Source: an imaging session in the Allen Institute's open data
# A motor cortex neuron that ignores the trial and stops for the drink

For 27 minutes, one neuron in the motor cortex of a mouse controlled a water spout. It brought the spout to the mouth on two trials out of three, which looks like skill. Yet it began its bursts just as readily between trials, when they earned nothing, and its activity played backwards would have won nearly as often.

The stronger influence ran the other way, from the task onto the cortex. Drinking stopped the neuron every time, for as long as the licking lasted. A second neuron stayed quiet for about fourteen seconds after each drop, and so carried the outcome of one trial into the next. The surrounding tissue brightened before most rewards, but only after the spout had started to move. This session shows a circuit reacting to a brain–computer interface, with no sign that it was getting better at driving it.

## The circuit and the task

The cells lie 125 µm deep in primary motor cortex, in the upper part of layer 2/3. Excitatory neurons in this layer combine input from sensory cortex, thalamus and each other, and feed the deeper neurons that send commands out of the cortex. In this six-month-old female they made the calcium indicator GCaMP6s. Activity is given as ΔF/F, the percentage rise in fluorescence above a cell's resting level. Twenty hand-picked cells were followed through the task and through rest periods before and after it.

One of them was the conditioned neuron. Each trial began with a tone and the spout out of reach. Whenever the neuron's fluorescence exceeded a threshold, the spout stepped closer, faster for brighter signals and, after the first few trials, with a delay of about 0.1 s. If it arrived within 10 s, a lick released water. The next trial could not begin until the neuron had stayed below threshold for half a second.

A blue light came on for 1 to 8 s after every trial, probably a masking flash used as a control for optogenetic experiments. No cell responded detectably to its onset. A separate block of light pulses preceded the last rest period.

In published work on this task, mice typically improve within tens of trials, and the conditioned neuron roughly doubles its response by trial 40 while most neighbours change little (Daie et al., 2026, preprint). This mouse's training history is not recorded. She appeared to know the spout well, since her licking usually began within 0.2 s of its arrival.

## 1. The conditioned neuron wins without attending to the trial

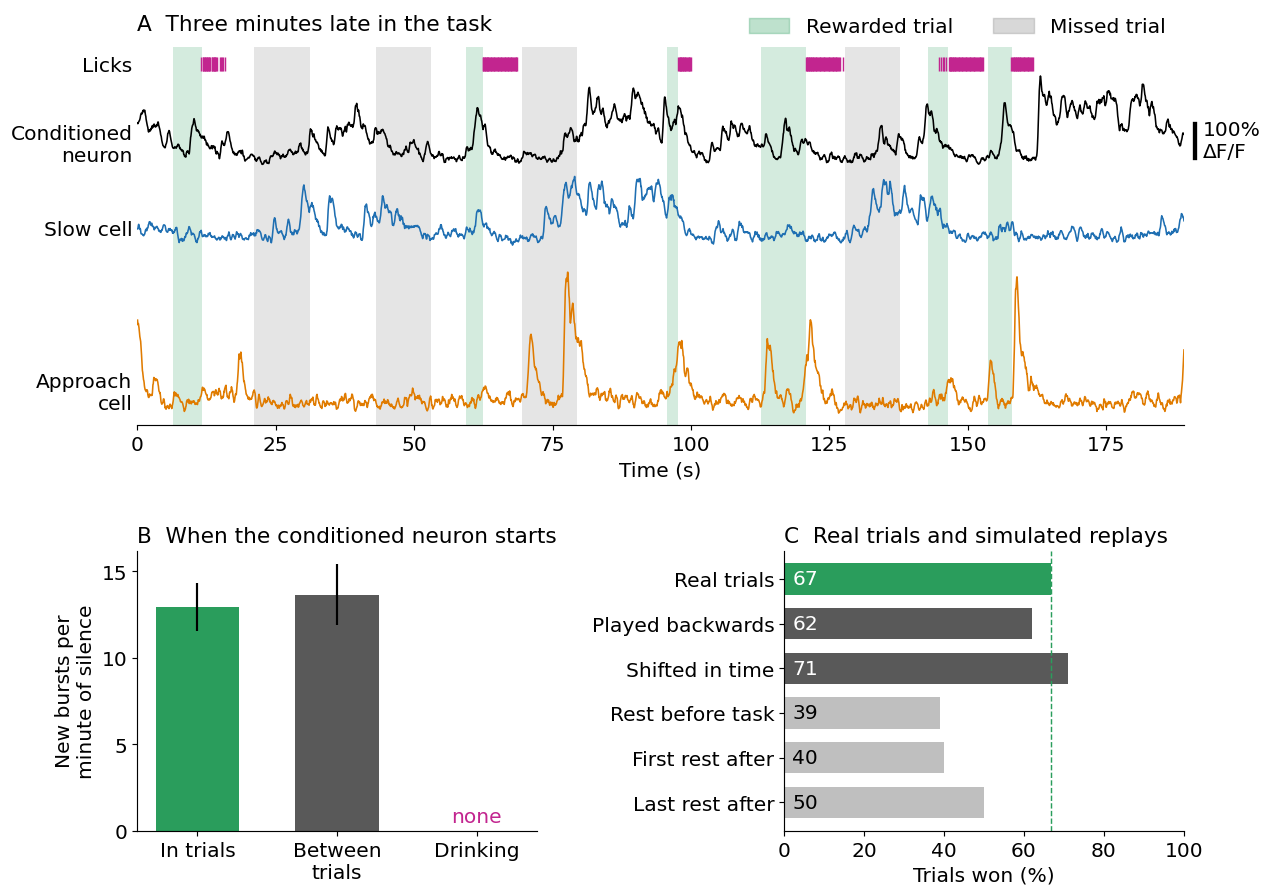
The mouse earned water on 64 of 96 trials, 33 in the first half and 31 in the second. The spout took a median of 4.8 s to arrive in the first half and 5.5 s in the second. The neuron's activity per trial averaged 43% ΔF/F in both halves, and it showed no rise over the first 40 trials either.

A neuron under deliberate control should start firing more readily when firing pays. This one, once silent, began a new burst at a rate of 12.9 per minute during trials and 13.7 per minute between them (panel B). In the first two seconds after the tone the rate was 9.3 per minute. Its fluorescence did rise by 12% around the tone, but a trial could only start after a lull, and part of that rise was shared with the surrounding tissue.

Its timing added little to the score. A simulated spout, tuned to reproduce the outcome of 93 of the 96 real trials, won 62% of trials when driven by the neuron's activity played backwards. It won 71% when the activity was shifted to arbitrary times. The real figure was 67% (panel C).

One result points the other way. Activity recorded at rest won only 39% of simulated trials before the task, and 40% and 50% after it. The neuron was strongly active for 25% of the first rest period and 37% of the task, then 32% and 40% of the later rests. The task may therefore have raised its activity in a general way, through arousal or fast early learning. Each rest lasted only five to seven minutes, so this comparison is rough.

The likely explanation for the score is that the neuron was busy. It was the most active of the twenty, and even its resting bursts would have paid on four or five trials in ten. A guess is that this left little pressure to discover what produced them.

## 2. Left alone, it stays on long enough to stall the task

The neuron's bursts could run together into plateaus, like the one at the right of panel A. Bouts of activity that began between trials lasted a median of about 6 s. Of 52 such bouts, 19 exceeded 8 s and the longest ran for 28 s. Bouts that began within a trial lasted a median of 2.7 s, and only 2 of 71 exceeded 8 s. About two thirds of the bouts begun in trials won water, and drinking then cut them short.

As a result, 73% of the neuron's above-threshold signal fell in the waits between trials, which took up 44% of the time. Only 20% fell within trials, which took up 40%. Because a new trial required a lull, the neuron also held up its own next chance. It delayed the task by more than 5 s on 22 occasions and by about five minutes in total.

It would be tempting to conclude that the mouse had learned to fire at the wrong time, but the rules are enough to produce this uneven share. Activity ends a trial and prolongs a wait, so activity collects in the waits. The backwards replay put a similar 18% of the signal inside trials. Plateaus also appeared at rest, including one of about 20 s before the task began.

The experimenter lowered the threshold by 17% for trial 73 and later raised it partway back. The neuron's resting brightness had been fading, by 13% over the whole task. In those last 24 trials the success rate did not improve, and the mean delay grew from 1.8 to 7.7 s. A lower threshold makes the required lull harder to achieve, but the old threshold would still have given delays of about 4 s. The neuron itself had become busier, averaging 57% ΔF/F over trials and waits together, against 38% earlier. The extra activity fell in the waits, where it earned nothing.

The indicator fades in about a second, so plateaus this long imply continued firing. They probably follow some slowly changing input, perhaps related to a held posture. The neuron's neighbours did not share them closely: its strongest correlation with any other cell was 0.17.

## 3. Drinking switches it off

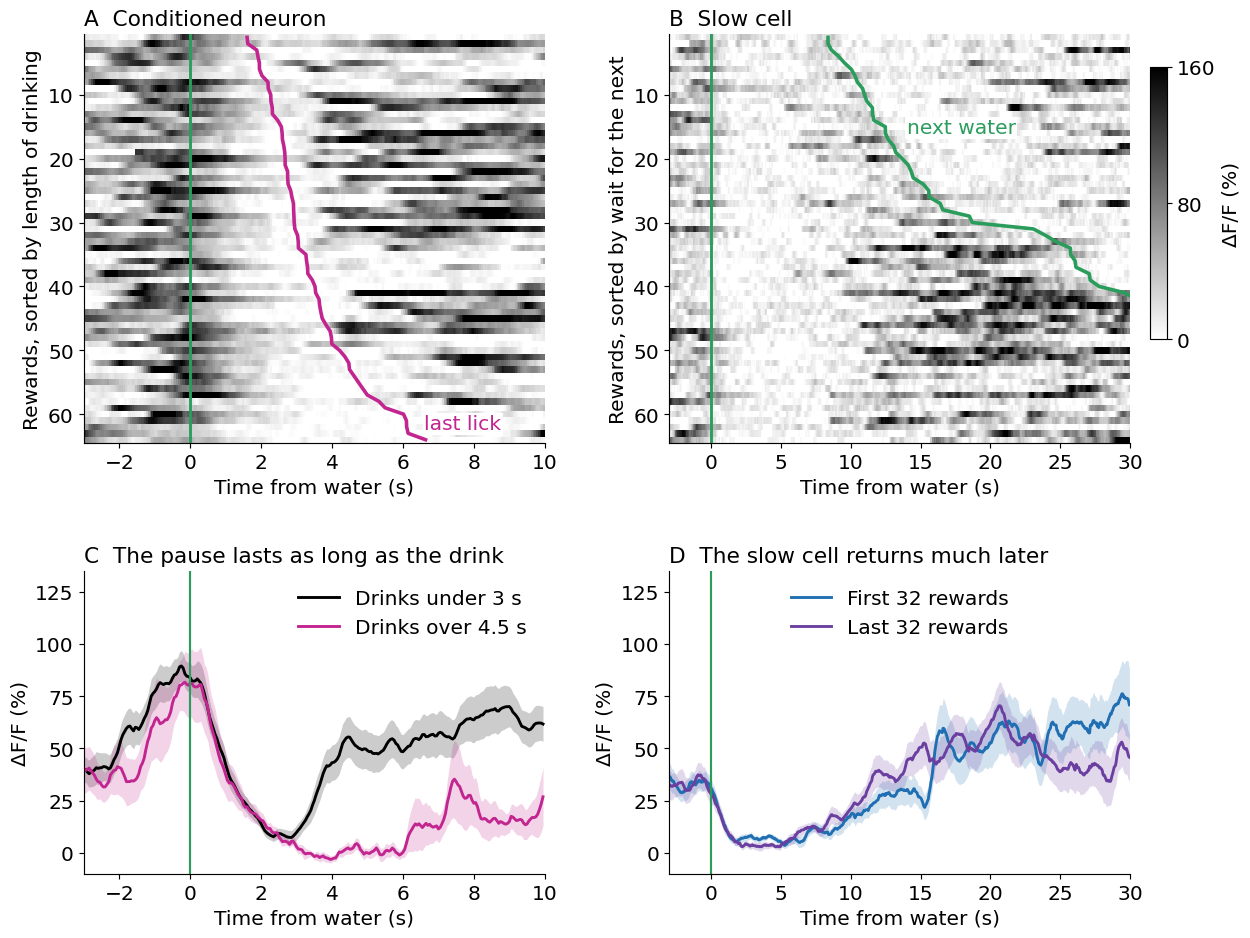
After each reward the mouse licked about 7.5 times a second for a median of 3.0 s. The conditioned neuron fell from 80% ΔF/F just before the spout arrived to 8% in the last second of licking. The fall had a time constant of about 1 s. That is roughly how fast the indicator fades by itself, which suggests that firing stopped almost at once.

Across all 64 drinks the neuron never began a new burst. It spent 111 s silent while the mouse drank, and at its usual rate that time should have held about 24 bursts. Tongue movement alone may not be the switch: during the one long bout of licking at an empty spout, the neuron burst to 160% ΔF/F.

Any burst must end, and rewards always followed bursts, so the pause could have been simple recovery. But its length followed the mouse's behaviour (panels A and C). Four seconds after the water, the neuron was back at 43% ΔF/F if the drink had lasted under 3 s (31 rewards). It was still at its resting level if the drink lasted over 4.5 s (11 rewards; p < 0.001). The bursts before the two kinds of drink peaked at similar levels, and the difference held among late trials alone. After just over half of the drinks the neuron resumed before the next trial, a median of 1.4 s after the last lick.

The quieting extended beyond this cell. Five of the twenty cells were less active during drinking than a few seconds before the reward, and none was significantly more active. Calcium events across the population fell from 2.9 per cell per minute in trials to 0.9 once drinking was under way.

The anterior lateral motor cortex, which helps control licking, behaves quite differently. There most responsive pyramidal cells increase their firing with licking, and only about 15% are suppressed (Giordano et al., 2023). The cells recorded here may serve some other action that the mouse suspends while she drinks. They could be losing their excitatory drive or receiving local inhibition, and calcium signals cannot distinguish the two.

## 4. A second neuron stays quiet long after the water is gone

The second most active cell, here called the slow cell, had no control over the spout. It also shut down at reward, but it did not return when licking stopped (panels B and D above). Its activity averaged 5% ΔF/F between 2 and 6 s after water, and 52% between 15 and 25 s if no more water had come. Its first strong burst came a median of about 14 s after a reward and never sooner than 5.5 s. On 20 occasions it had not yet returned when the next reward arrived or the task ended.

This made the slow cell a good record of what had just happened. A few seconds after a trial ended, it averaged 64% ΔF/F following misses and 5% following rewards. Given one trial of each kind, its activity picked out the miss 95% of the time. That held in both halves of the session, and the difference was still present as the next trial began. One other cell showed a weaker version of the same pattern.

The two pauses look like separate processes. In the seconds after a drink the conditioned neuron was often firing hard while the slow cell stayed near rest, and overall their correlation was only 0.10.

The slow cell is not a simple clock, however. When the next trial was delayed after a reward, the spout stayed at the mouth, and the cell reached only about 20% even beyond 12 s. On one trial the mouse left the spout within reach for 32 s without collecting her water, and the cell stayed near rest. In the rest periods, after minutes without water, it averaged only 16 to 30%. It seems to fire most during the task, when water has been absent for a while and the spout is out of reach.

Motor cortex is known to carry signals of success and failure, with a trace that lasts into the next attempt (Levy et al., 2020, as summarised by Viaro et al., 2025). The slow cell could supply such a trace without computing an error. It need only follow a bodily or motivational state that water interrupts and that takes ten or twenty seconds to return. That mechanism is a guess.

## 5. The neighbourhood follows the spout

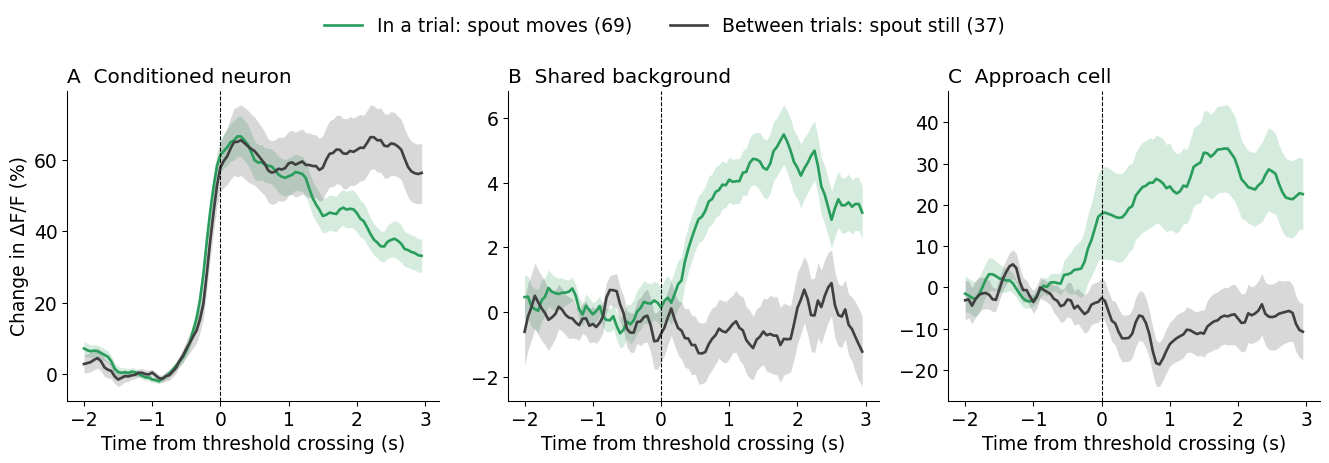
In the last second before the spout arrived, 15 of the 19 other cells brightened significantly. At first sight the mouse seems to be driving the whole area in order to drive one cell.

Much of that brightening was a shared background, the glow common to the thirteen quietest cells, which probably comes from the axons and dendrites around them. It rose by 6.5% before arrival. With the background subtracted, about four of the nineteen still clearly responded, and several more were borderline.

The task contains a natural test of which comes first. The conditioned neuron crossed its threshold both during trials, when the spout moved, and between trials, when it did not. Isolated crossings of the two kinds were almost identical in size, 69% and 68% ΔF/F over the first second (panel A). The background showed no build-up before either. After the 69 crossings that moved the spout, it rose by 3.1% within a second, starting between 0.25 and 0.5 s. After the 37 that did not, it changed by −0.8% (panel B; p = 0.0005 for the difference). The rise was still about 3% when no lick followed within 3 s.

A burst in the conditioned neuron therefore neither needs nor produces a general brightening. The glow appears when the burst has a consequence. Its probable source is the sound or touch of the moving spout, together with the mouse's preparation to drink. Movement-related activity is known to be widespread in the mouse brain (Wang et al., 2025). Here the brain itself shifted slightly as the spout moved. Allowing for that shift removed nearly half of the difference and left the rest borderline (p about 0.06), so part of the glow may be tissue movement and not firing.

The strongest individual responder, the approach cell, produced an event around 60% of spout arrivals, against 19% expected by chance. It too responded to crossings in trials and not to those between them (panel C). Its average appears to rise slightly ahead of the crossing, but that comes from a few large events, and the lead vanished when the spout had been still for the previous 1.5 s. This cell too probably follows the spout, or the mouse's reaction to it.

## 6. A few busy cells hold steady roles among many quiet ones

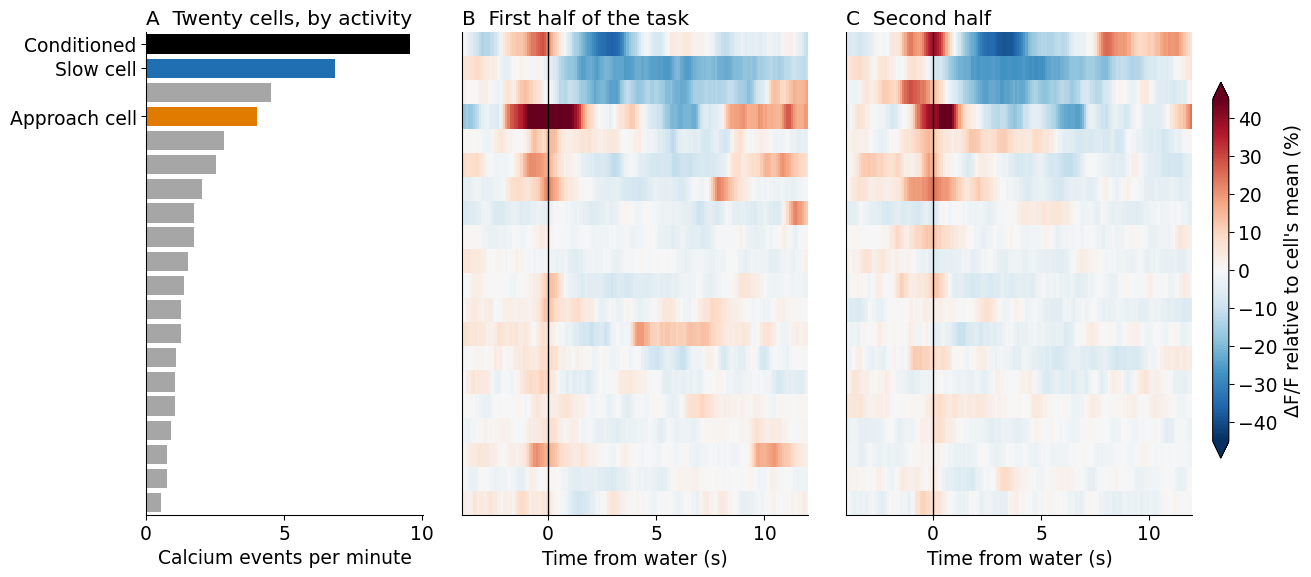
Activity was very unequal, even among cells chosen by hand. The median cell produced 1.4 clear calcium events per minute, within a range of 0.5 to 9.6. Four cells produced 53% of all 1,229 events. Pairs of cells were only weakly correlated, with a median of 0.08.

The busiest cell did not make the largest events. The conditioned neuron's typical event peaked at about 130% ΔF/F, and its largest was only twice that. The largest event in the task, about 880%, came from a cell that fired fewer than two events a minute, typically near 60%. That cell had no detectable relation to the tone, the spout's approach, drinking, the light or the time since water. It was one of at least five cells that responded to none of these once the shared background was taken out. Such cells may be waiting for inputs that this task rarely supplies, although their few events would also hide a weak preference.

The busy cells kept their roles. For the four most active, the pattern of activity around reward correlated at 0.71 to 0.91 between the two halves of the task (panels B and C). Across all twenty the median was about 0.6, much as between alternating trials, but it fell to 0.35 without the shared background. The clearest change was in the approach cell, whose rise before the spout arrived shrank from 73% to 28% ΔF/F, though too variably to establish a trend. The busy cells were probably expressing inputs they already had when the task began.

## How far this goes

These are twenty selected cells in one mouse on one day, and the slow cell and approach cell are single examples. Brain motion is an unlikely source of the main single-cell effects. Sideways displacement, measured about once a second, was typically 0.3 µm, and motion accounted for no more than 7% of the variation in the conditioned neuron or the slow cell. Licking was the only body movement available for comparison, so posture, whisking and arousal remain possible causes of all the slow changes.

Within those limits, the session shows how three usual signs of neural control can arise with no measurable improvement. The success rate was respectable because the neuron was busy. The neuron peaked at reward because its bursts caused the reward and drinking then cut them off. Its neighbours brightened alongside it, probably because the spout had begun to move.

